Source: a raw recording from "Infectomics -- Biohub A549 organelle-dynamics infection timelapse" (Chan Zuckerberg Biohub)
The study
An archive of live A549 human lung adenocarcinoma cells carrying fluorescent organelle reporters, filmed in 3D over time on the Mantis label-free and light-sheet microscope, uninfected or infected with Zika or dengue virus. With this marker there are 8 uninfected fields and 8 dengue fields.

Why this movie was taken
It is one field of the dengue condition (MOI 5, well C2), part of a systematic collection and not chosen for any event. Top panel: fluorescence; green is G3BP1, a cytosolic protein that gathers in stress granules; magenta is an mCherry viral infection sensor. The record does not describe its mechanism; from general knowledge, such flavivirus sensors are anchored in the endoplasmic reticulum and enter the nucleus once cut by the viral protease. Bottom panel: label-free phase of the same field, one plane. 125 frames, 10 min apart, from 4.5 to 25.17 h after infection (taking the archive's 'hours post perturbation' as the first frame); 0.177 µm per pixel. The fluorescence is a projection that may not span the whole cell depth, shown with gamma 0.7 and fixed contrast; the brightest parts can saturate. Bleaching, drift and focus are uncorrected. Fields of one well may overlap.

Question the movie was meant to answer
Do the distributions of G3BP1 and the sensor, and cell appearance in phase, change over time in dengue-exposed cells, and if so when and in which cells?

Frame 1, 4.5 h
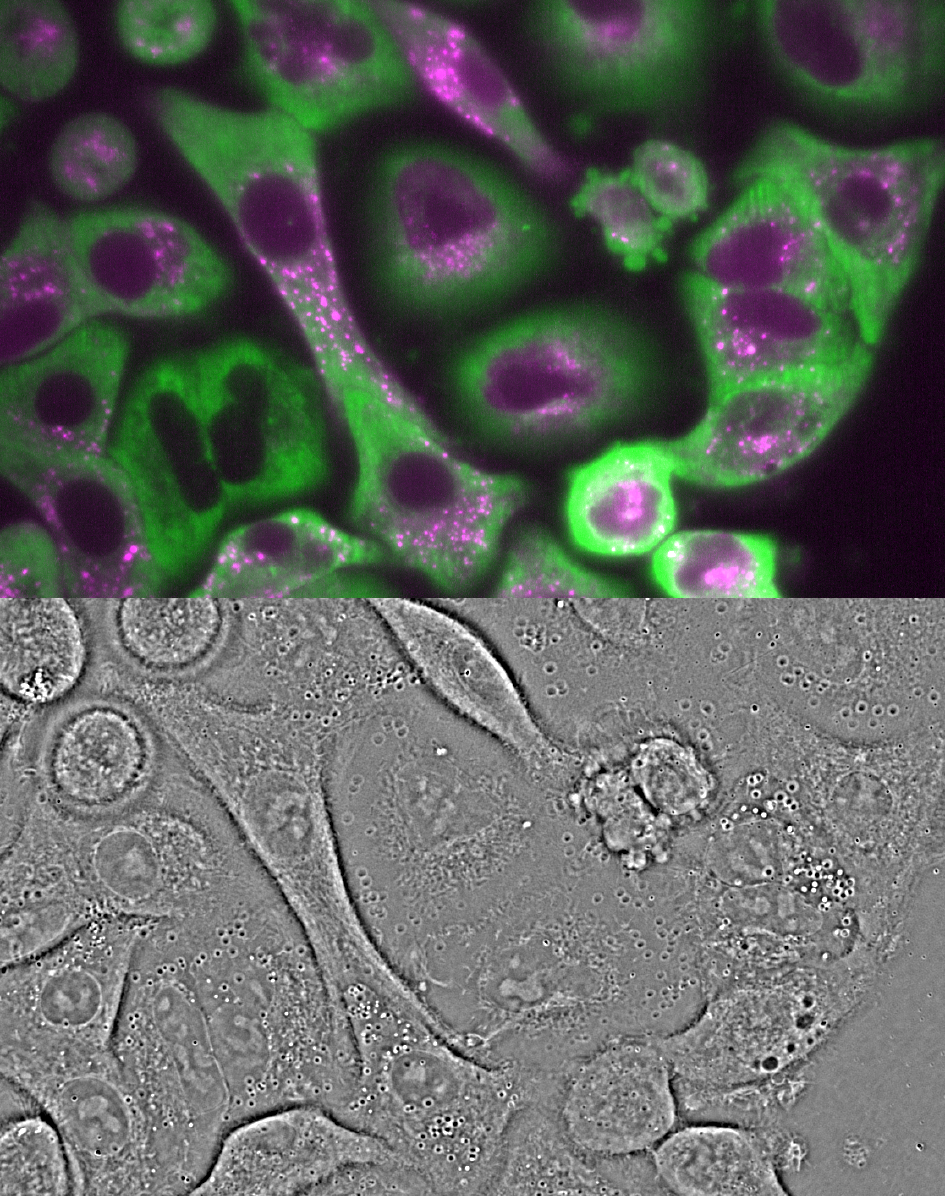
These A549 lung epithelial cells have been exposed to dengue virus for 4.5 h. Dengue's RNA genome is translated at the endoplasmic reticulum into a polyprotein that the viral protease helps cut; the membrane then hosts RNA replication. Sensor moving into the nucleus would probably report that protease. G3BP1 tests the host's stress response: when translation initiation stalls, it normally condenses with untranslated mRNA into stress granules, though other work shows that flaviviruses can suppress their assembly.

For now, most cells look unstressed. G3BP1 is spread through the cytoplasm and excluded from nuclei, without obvious granules, and phase shows intact nuclei with nucleoli. The sensor sits mainly in puncta beside the nucleus rather than in a clear reticular network, so some may be in lysosomes or aggregates. Many nuclei also hold a faint sensor haze, absent from the two nuclei of a binucleate-looking cell with almost no sensor. That haze is probably basal leakage or out-of-focus light, and cannot by itself mark infection.

The cells are not uniform: two rounded, G3BP1-bright cells carry small bright spots where both signals overlap, which thickness or saturation could exaggerate. A small adjoining pair is blebbing, either dying or finishing division.

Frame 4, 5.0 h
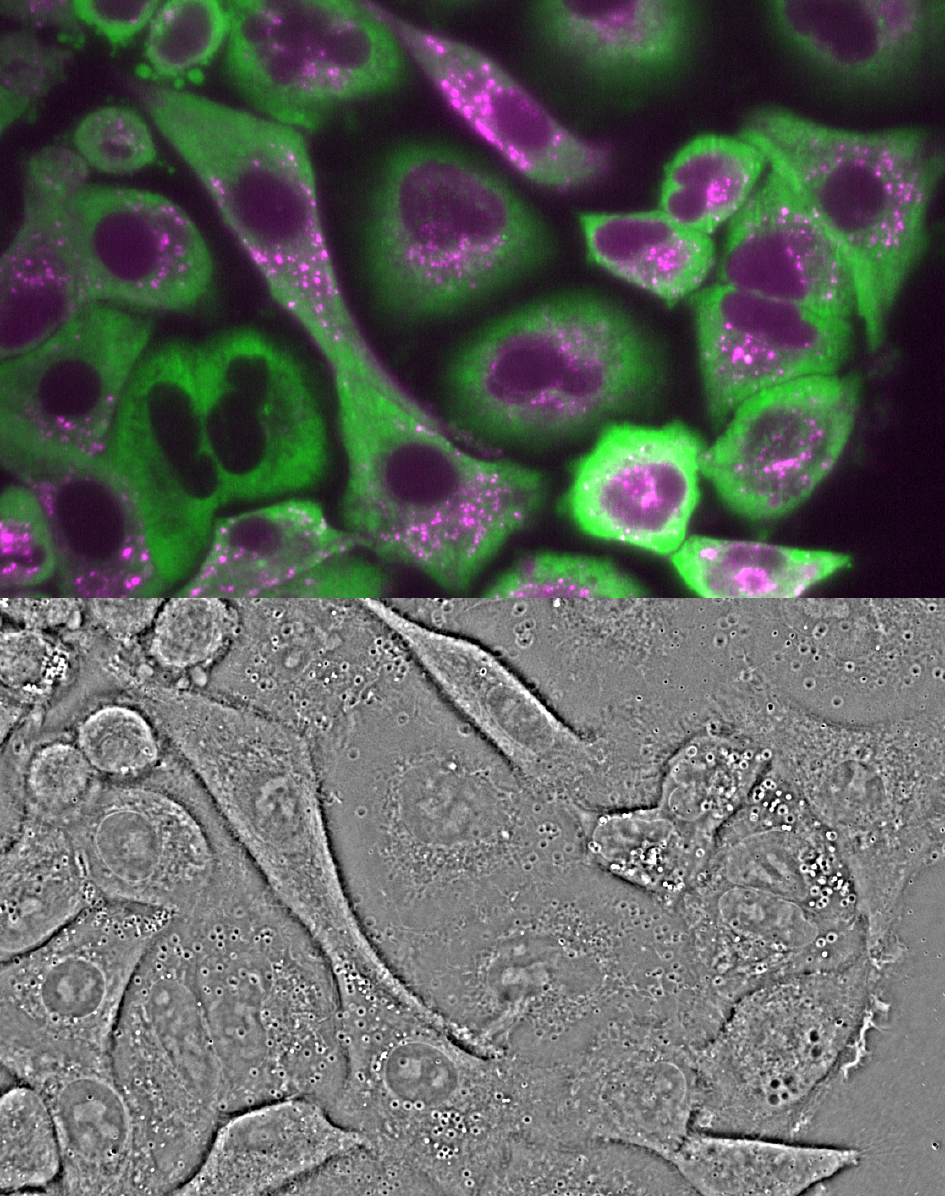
The blebbing pair was finishing division, not dying. Over about 20 min its blebs retract and the two daughters re-spread. Each rebuilds a nucleus that excludes G3BP1, and sensor puncta regroup beside it. Blebbing is common in late mitosis, when cortical tension is high and uneven, and here it is fully reversible. A rounded cell near the left edge also splits into two between 4.7 and 4.8 h, and a rounded neighbour above it blebs and probably divides too. Exposure to virus has therefore not stopped the cell cycle in these cells.

The daughters' new nuclei acquire sensor haze almost immediately. This favours import of a small soluble pool over out-of-focus light alone, but does not show protease cleavage.

The two G3BP1-bright cells flatten, and one extends a briefly ruffled protrusion. They may be recent daughters as well, their brightness partly reflecting thickness. Elsewhere G3BP1 stays diffuse, with no widespread granule assembly and no clear jump in nuclear sensor.

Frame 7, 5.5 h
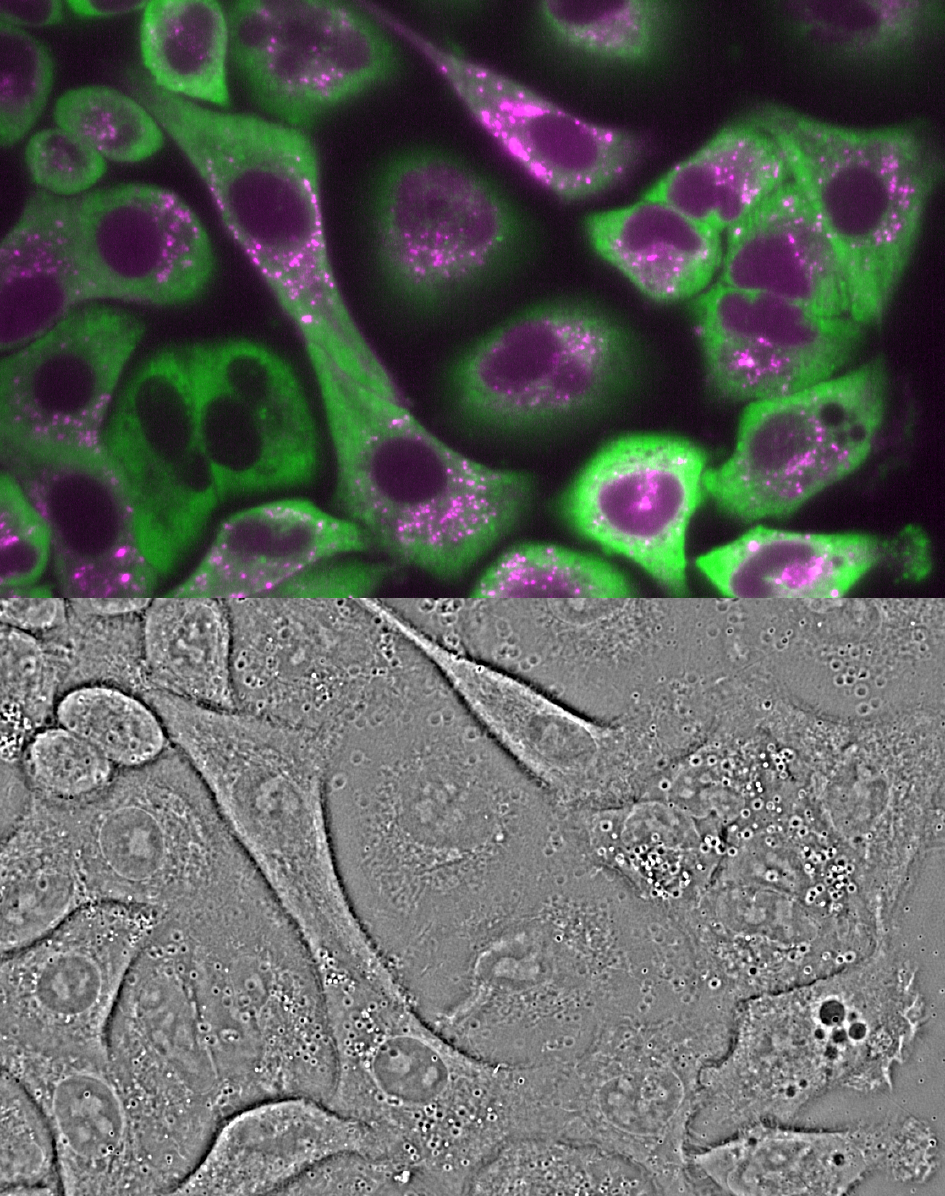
At its free edge, one cell at the right of the cluster is probably taking up fluid by macropinocytosis. Its membrane ruffles continuously, and by 5.2 h a large round vacuole has appeared just behind the ruffles; several cluster there by 5.5 h. Both G3BP1 and sensor are excluded, as expected of fluid-filled, membrane-bound compartments. Fusion or swelling of the small vacuoles already present at 5.0 h could contribute. Virus-induced vacuolation is possible, but the ruffles beside them and normal-looking neighbours make it less likely.

The cell below pushes out a lobed, G3BP1-containing protrusion at 5.3 h, so its edge is also highly active.

Recovery from division continues. The central-right daughters flatten into the cluster, and the blebbing cell near the upper left smooths and re-spreads around a nucleus, consistent with mitotic exit. In the G3BP1-bright cell, the overlapping spots become less conspicuous as it spreads, arguing against growing stress granules. Nuclear sensor shows no clear rise.

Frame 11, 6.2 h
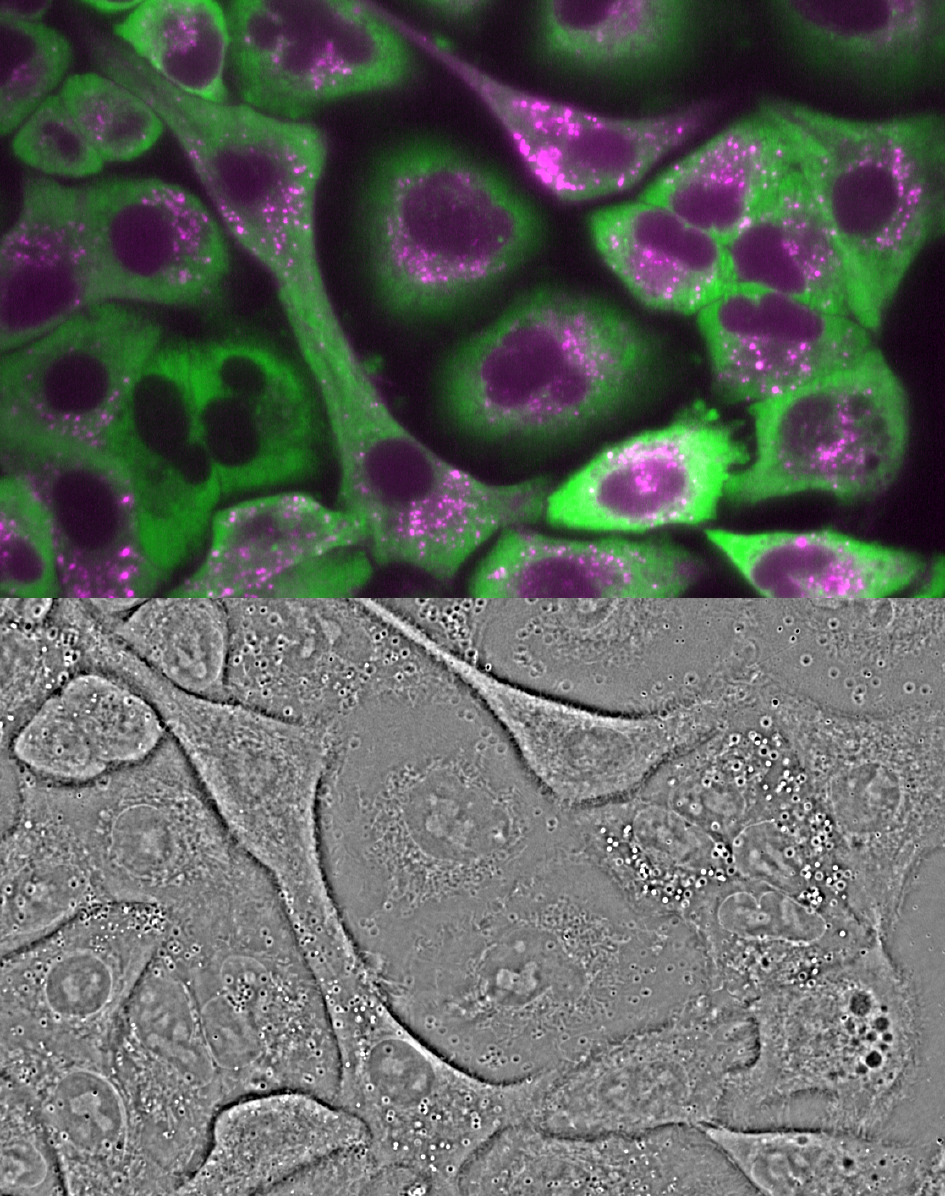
The macropinocytosis-like burst is winding down in the vacuolated cell while its neighbour becomes more active. The vacuolated cell still ruffles at 6.0 h, but by 6.2 h its free edge is smooth and rounded. The largest vacuole has given way to several smaller ones, suggesting shrinkage or division as well as new uptake; the cell remains spread, with diffuse G3BP1.

The G3BP1-bright cell polarizes and extends small, lobed protrusions toward that neighbour from 5.7 h, probably through local actin remodelling. The cell below withdraws its lobed protrusion by 5.8 h and elongates. In the bright cell the overlapping spots are again distinct, so their earlier fading no longer argues against condensates; sensor puncta over saturated G3BP1 remain an alternative.

The upper-left daughters flatten and press together as they re-spread. In the spindle-shaped cell, sensor puncta gather into coarse clumps beside the nucleus, perhaps lysosomal clustering or aggregation. No nucleus shows a convincing sensor rise.

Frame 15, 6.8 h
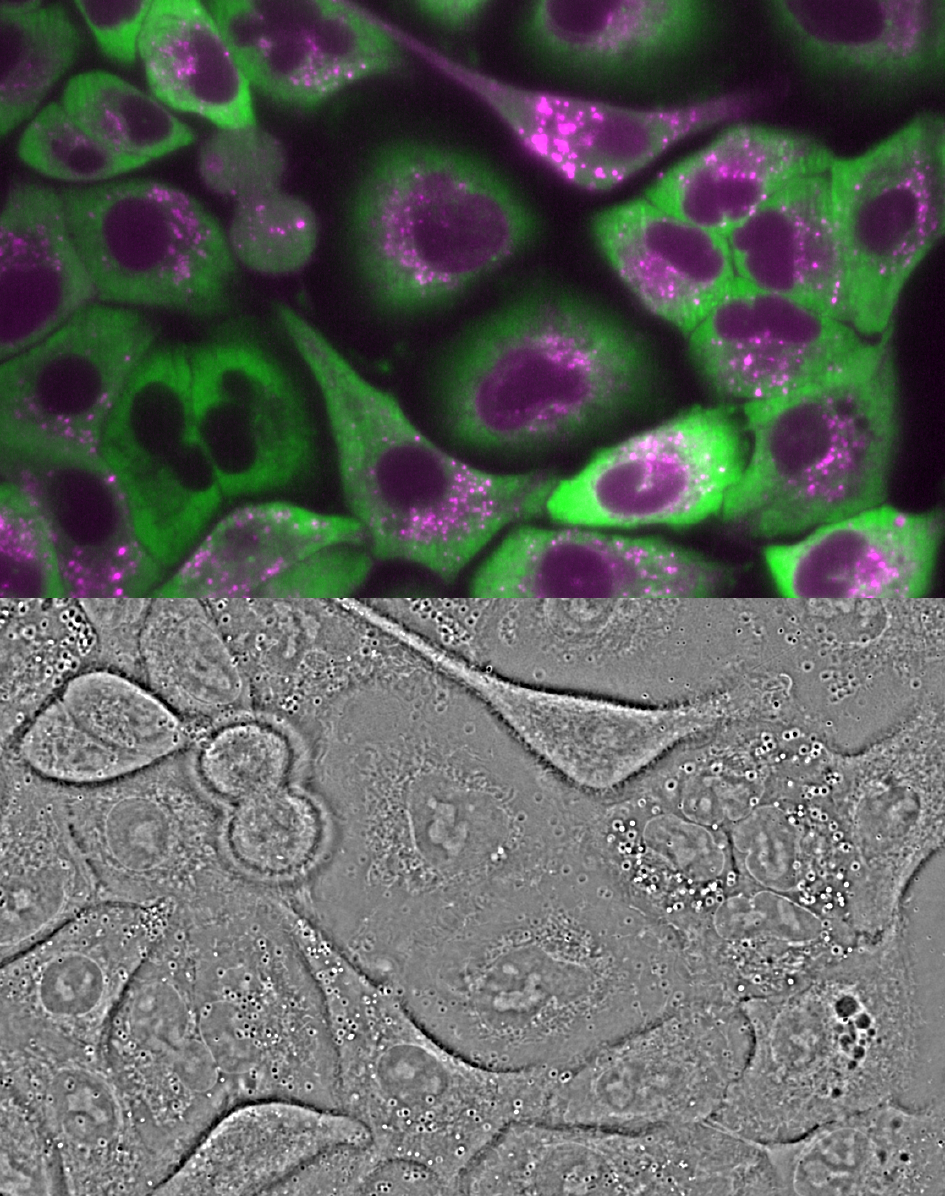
The elongated cell in the upper left passes through mitosis in about 40 min. At 6.2 h it is spread, with an interphase-like nucleus; by 6.3 h it retracts its tail, and by 6.5 h its nuclear border has gone and G3BP1 fills the body evenly, as expected once the envelope breaks down. It rounds by 6.7 h and is cleaved into two spheres by 6.8 h. Division thus continues despite exposure. G3BP1 forms no granules; its dimming may reflect the rounded cell rising out of the projected depth.

The bright cell's ruffles vanish at 6.3 h, return by 6.5 h, then subside as its edge meets the vacuolated cell, which has spread toward it. That cell's persisting vacuoles suggest slow resolution.

The line inside the bright cell's nucleus carries both sensor and G3BP1, so it is probably cytoplasm in a nuclear fold, not sensor import. In the spindle-shaped cell, sensor clumps resolve into rounder, separate bodies. No nucleus shows a sustained sensor rise.

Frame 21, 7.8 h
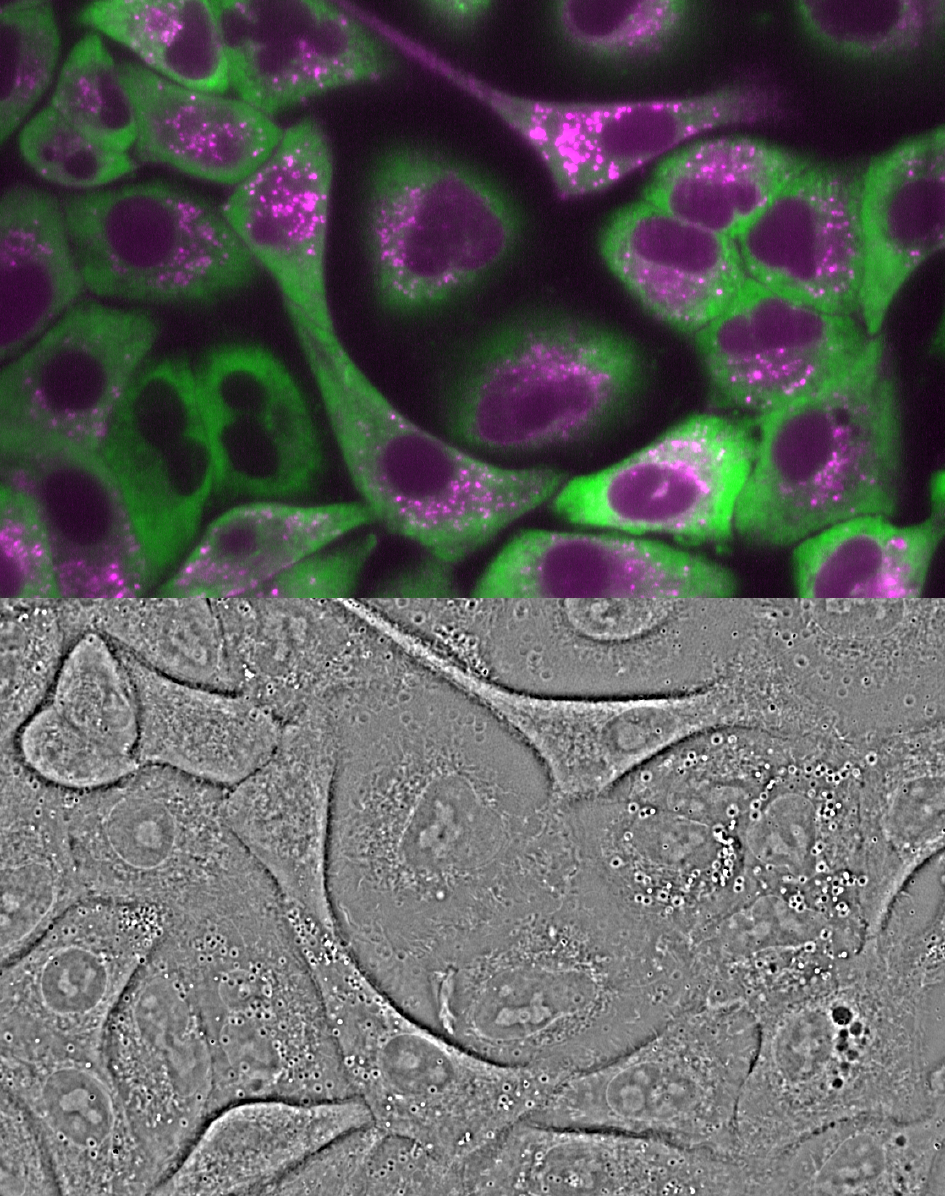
The new daughters complete mitotic exit and rejoin the epithelium within an hour. They elongate by 7.0 h, lose their rounded outline by 7.3 h, and by 7.8 h are flat. The upper one presses against the older daughter pair; the lower one tapers toward the cell below. Cortical relaxation and renewed adhesion probably drive this. Their G3BP1 signal recovers as they flatten, supporting the idea that its mitotic dimming came largely from cell height rather than protein loss. In this lower, tapered daughter, sensor puncta crowd across the nuclear region, so import cannot be judged there.

The bright cell ruffles again around much of its edge at 7.7 h, then largely subsides by 7.8 h. Such brief bursts fit pulsed actin protrusion better than lasting injury. Its neighbour's vacuoles persist without a new burst.

The sensor-poor "binucleate-looking cell" now looks like two abutting cells, each with paired or deeply lobed nuclei. Elsewhere, G3BP1 remains diffuse, and no nucleus gains sensor convincingly.

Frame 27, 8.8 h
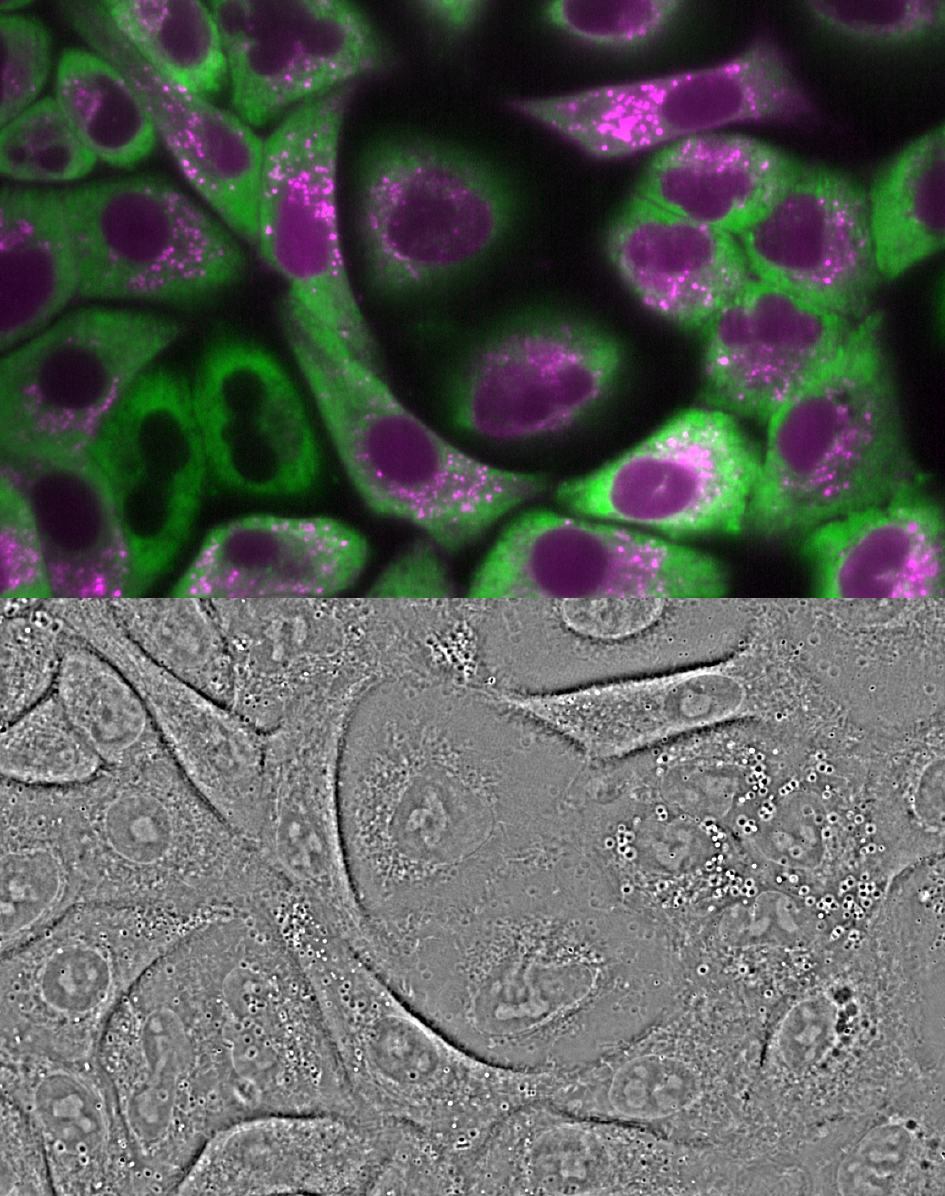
The spindle-shaped cell releases its rear. Its long tail still spans the gap at 8.2 h, but by 8.3 h it has snapped back to a short taper, leaving a compact body by 8.8 h. So fast a recoil after slow stretching suggests that adhesions at the tip gave way under actomyosin tension, as in normal migration. Its sensor clumps stay beside a comparatively dim nucleus.

In the neighbouring vacuolated cell, the vacuoles shrink only slightly: the largest goes from about 3.0 to 2.5 µm across between 8.0 and 8.8 h, and a row of them remains beside the nucleus. Slow loss of fluid fits maturing macropinosomes and gives no sign of progressive viral vacuolation. The bright cell ruffles briefly at 8.0 h, then settles.

The two daughters of the 6.8 h division keep spreading. The upper one stretches into a narrow wedge between neighbours. In its sister, the tapered cell, the nucleus emerges from the crowded puncta with a somewhat stronger sensor haze than most neighbours. It is worth following, but overlying puncta, cell thickness or import of soluble sensor after mitosis could explain it. G3BP1 remains diffuse, without widespread granules.

